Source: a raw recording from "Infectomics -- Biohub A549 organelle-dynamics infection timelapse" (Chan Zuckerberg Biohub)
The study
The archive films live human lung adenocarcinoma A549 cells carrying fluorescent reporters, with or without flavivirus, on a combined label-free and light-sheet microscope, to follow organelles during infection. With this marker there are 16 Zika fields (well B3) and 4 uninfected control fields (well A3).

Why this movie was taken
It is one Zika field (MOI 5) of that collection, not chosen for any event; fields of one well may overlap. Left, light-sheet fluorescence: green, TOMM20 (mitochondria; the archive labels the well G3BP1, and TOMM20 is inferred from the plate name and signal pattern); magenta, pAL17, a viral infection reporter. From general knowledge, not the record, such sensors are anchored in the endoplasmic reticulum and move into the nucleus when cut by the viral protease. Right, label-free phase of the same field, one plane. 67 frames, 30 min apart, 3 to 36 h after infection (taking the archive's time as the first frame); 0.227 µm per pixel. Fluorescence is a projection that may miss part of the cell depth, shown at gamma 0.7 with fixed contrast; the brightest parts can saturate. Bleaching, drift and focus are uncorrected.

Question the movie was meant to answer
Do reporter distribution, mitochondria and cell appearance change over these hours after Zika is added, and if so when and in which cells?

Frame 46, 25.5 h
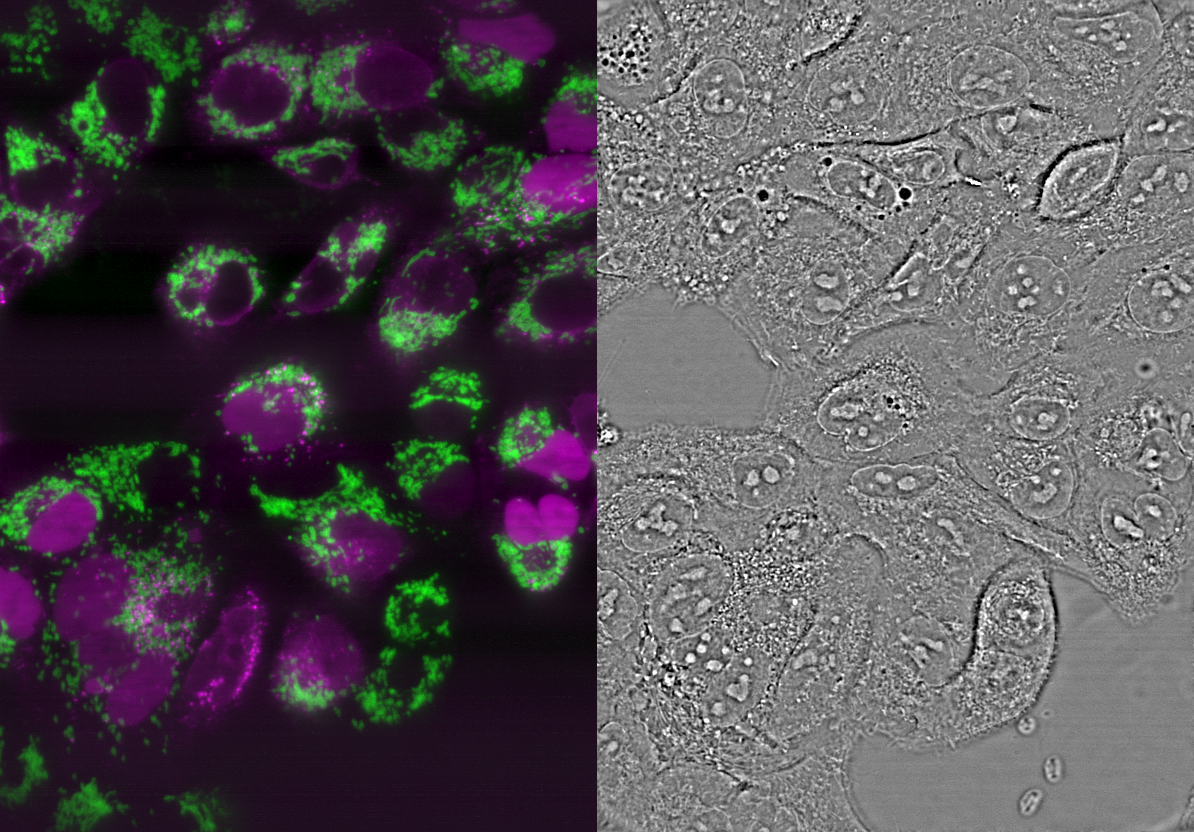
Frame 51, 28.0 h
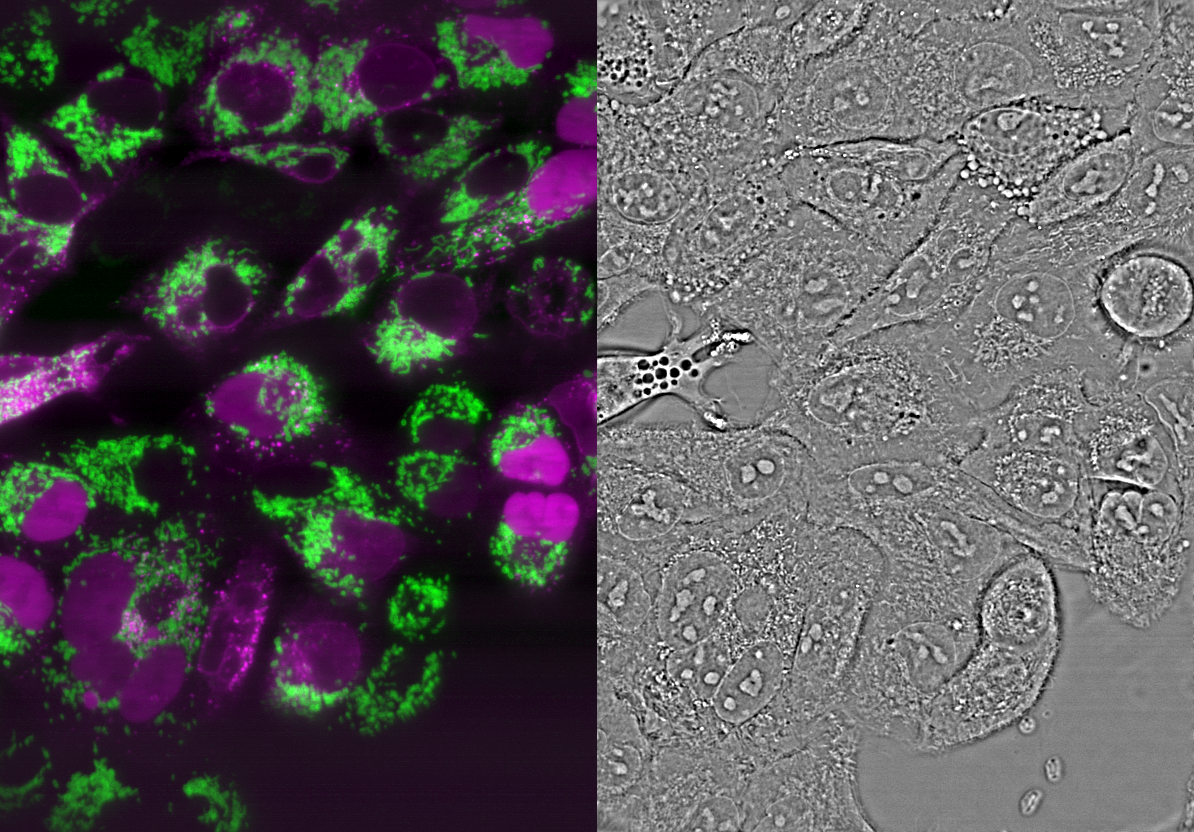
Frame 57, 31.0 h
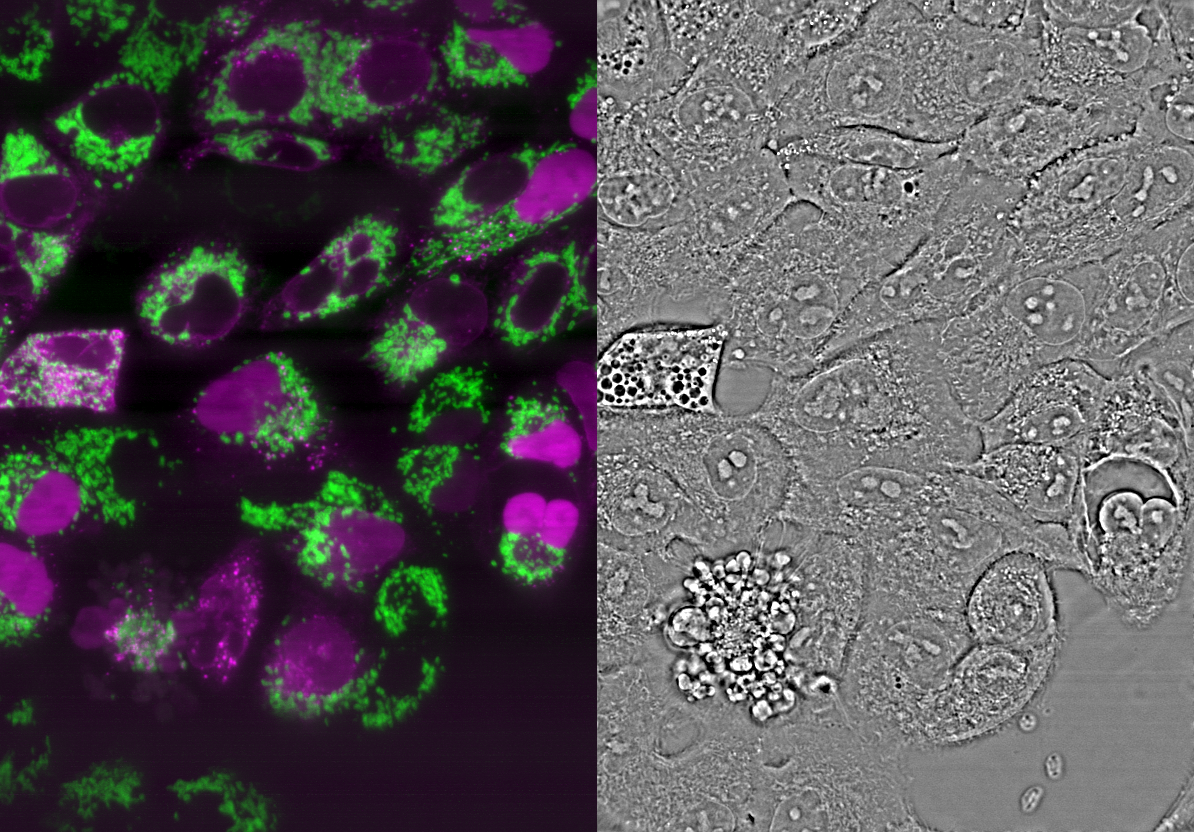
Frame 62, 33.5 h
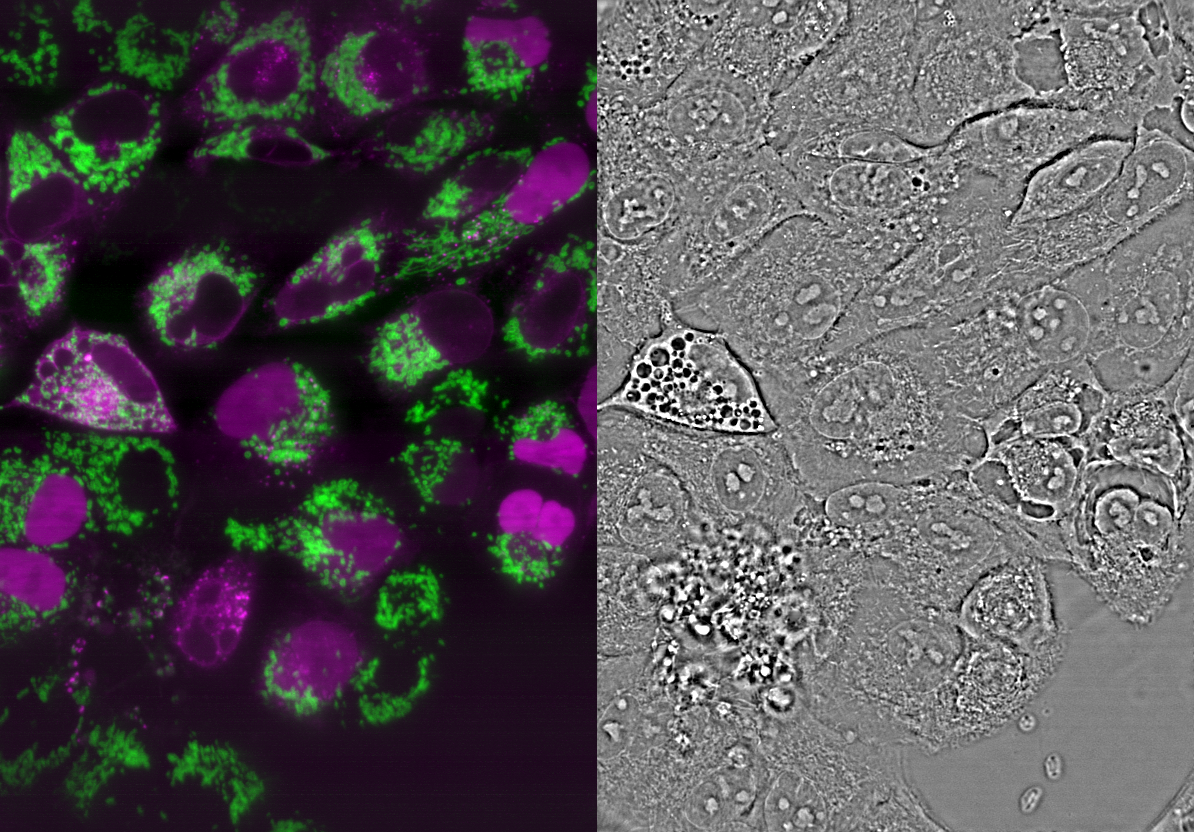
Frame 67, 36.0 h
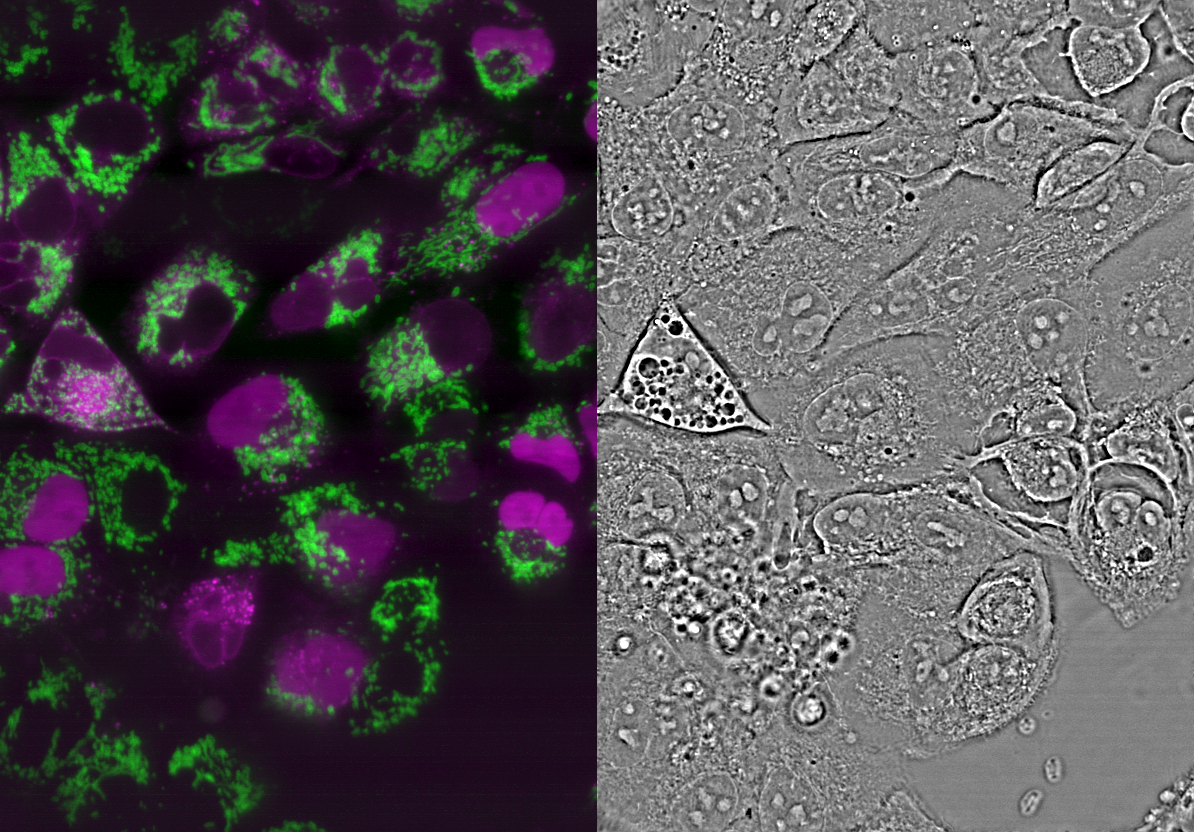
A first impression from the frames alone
Loss of cell-cell contact appears to start at pAL17-positive cells and spread to their neighbours. Seen in phase: a smooth cavity opens in the right-edge cluster from about 28.5 h. By 33 to 36 h neighbours contract around it, leaving smooth lacunae with thick borders, and similar smooth outlines appear near the top-right positive cell at 33 to 36 h. The rest of the sheet stays largely flat. Inference: cells with active viral protease may lose adhesion or gain contractility and pull the sheet apart locally, well before any positive cell dies. The notes treat the cavity as one gap and do not consider a spatial link with positivity. Two sites are too few for a correlation, and mitoses at the top edge may have opened some of the top-right spaces.

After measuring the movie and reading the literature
Gaps open beside Zika-active cells in flat sheets
About 28 hours after Zika virus was added, smooth walled-off gaps opened around living lung cells, on average nearer to cells showing viral protease activity than chance, in 4 of 4 infected fields from one well and 0 of 2 uninfected fields.

First, what was not tested. Distance of gaps to unfilled nuclei was not measured, infection was not stained independently of the reporter, and no junction or myosin marker exists here. Marking was by eye and not blind; the automatic detector failed.

What is seen: in the main movie a flat sheet begins to come apart locally about 28 h after Zika is added. Two right-edge cells with strongly filled pAL17 nuclei are in contact at frame 49; a slit appears at frame 51 and becomes a smooth cavity by frames 52-53 that lasts to the end, with both cells still there. From frames 57-61 cells to their left shrink behind thin bright rims. A second site forms beside a moderately filled cell at top right at frames 57-60, before the nearby mitoses at frame 63.

Walled gaps appear in 4 of 4 Zika fields opened and 0 of 2 uninfected fields, which had become nearly confluent and show mitotic rounding and one strap-like contracted cell. All Zika fields share one well, so this is one comparison of two wells.

The 47 marked gaps lie on average 7.7 um from a filled nucleus, against 14.8 um for shifted patterns (pooled p about 0.001). Single fields are uneven (p 0.014 to 0.125), an earlier mask was mostly weaker, and 62 of 78 filled objects have no gap beside them. Filling is associated with gaps, not sufficient, and not shown to cause them. The four earliest sites followed by eye each abut a filled nucleus.

Spread to neighbours rests on one sequence. The measured neighbour's nucleus stays unfilled (grey 40-48), but it expresses little reporter and may itself be infected. I put spread at 15%.

Rims, septa and bridges suggest cells retracting while edges stay attached, so 'loss of cell-cell contact' is too strong. Phase is one plane and fluorescence a projection: neither can invent structures that grow over hours and differ between wells, but they could hide thin cytoplasm above or below a gap, so gaps, vacuoles and blisters are not fully separated. Fluorescence inside gaps was inconclusive in the main field.

No paper accompanies the record. The nearest print result opened is impedance of Zika-infected A549, falling from about 24 h and ascribed to rounding (PMC9431523). Our gaps may be a local, visible part of that decline (inference). Polarized Caco-2 keep their barrier at 48 h (PMC6688342). What is left as new is the single-cell view. All 16 and 4 fields scored blind, with distances to filled and unfilled nuclei, would decide the link.

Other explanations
1) For the apparent spread: independent onset in neighbours that are infected but express little reporter (about 50%), or mechanical pulling by the first cells (about 15%); rest undecided. The neighbour's nucleus is dim throughout (40-48), which cannot separate these. 2) Large intracellular vacuoles or fluid blisters rather than gaps, about 15%. For: rounded scalloped compartments with thin septa around one cell. Against: position at cell edges, featureless floors, bridges; no depth data. 3) Mitosis or motility, about 5%. For: mitoses near top right. Against: none seen in the right cluster, top-right gaps precede the local mitoses, and controls with mitoses and one strap-like contracted cell show no walled gaps. 4) Well difference (density, medium, light) rather than infection, about 12%: controls came from one other well; closeness to filled nuclei argues against but does not exclude it. 5) Focus or display artefact, about 2%: structures build over many frames, locally.

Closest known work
Nearest opened: PMC9431523 (passages read): impedance of A549 infected with Zika MR766 falls from about 24 h, ascribed to morphology change and rounding, with detachment near 60 h. Same cell line and time window; bulk readout, no single-cell gaps, no protease reporter. Left as new: a single-cell view of walled gaps in a still-attached sheet and their closeness to filled nuclei. Also opened: PMC6688342 (passages): polarized Caco-2 keep TEER and dextran barrier to 48 h after Zika, the opposite outcome in another cell type; it cites junction protein degradation by other flaviviruses. Search summaries only, not opened: PMC6829373, PMC6759472 (Zika and tight junctions in placenta and brain endothelium); PMC8888635, PMC11852777 (junction loss with H5N1 and measles); PMC9555206, PMC7697661 (Zika-induced intracellular vacuoles).

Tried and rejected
An automatic dark-smooth-region detector failed its positive control, marking nucleoli and missing visible lacunae, and counted more in controls than in Zika fields: discarded, so lacuna counts are by eye only. A texture-area curve of the main cavity fell to zero while the cavity was visible: discarded, no growth rate given. A first filled-nucleus mask at 100-140 missed nuclei seen as filled and gave mostly weaker results; it was replaced by a smoothness-based mask after seeing that, which is a choice made after the result. Marking used phase images but I had already seen the fluorescence, so it was not blind. Lacunae in one cluster are not independent; the shift test keeps the pattern but wraps at edges, drops points falling in filled nuclei, and allows shifts onto cell-free ground, which may inflate the null distance. Lacuna fluorescence was inconclusive in main (magenta 25.5 inside, 29 cell-free, 30 cytoplasm); other fields gave 17-20 inside v 33-40 cytoplasm, but cell-free ground in other2 was 3, well below its lacunae at 19.

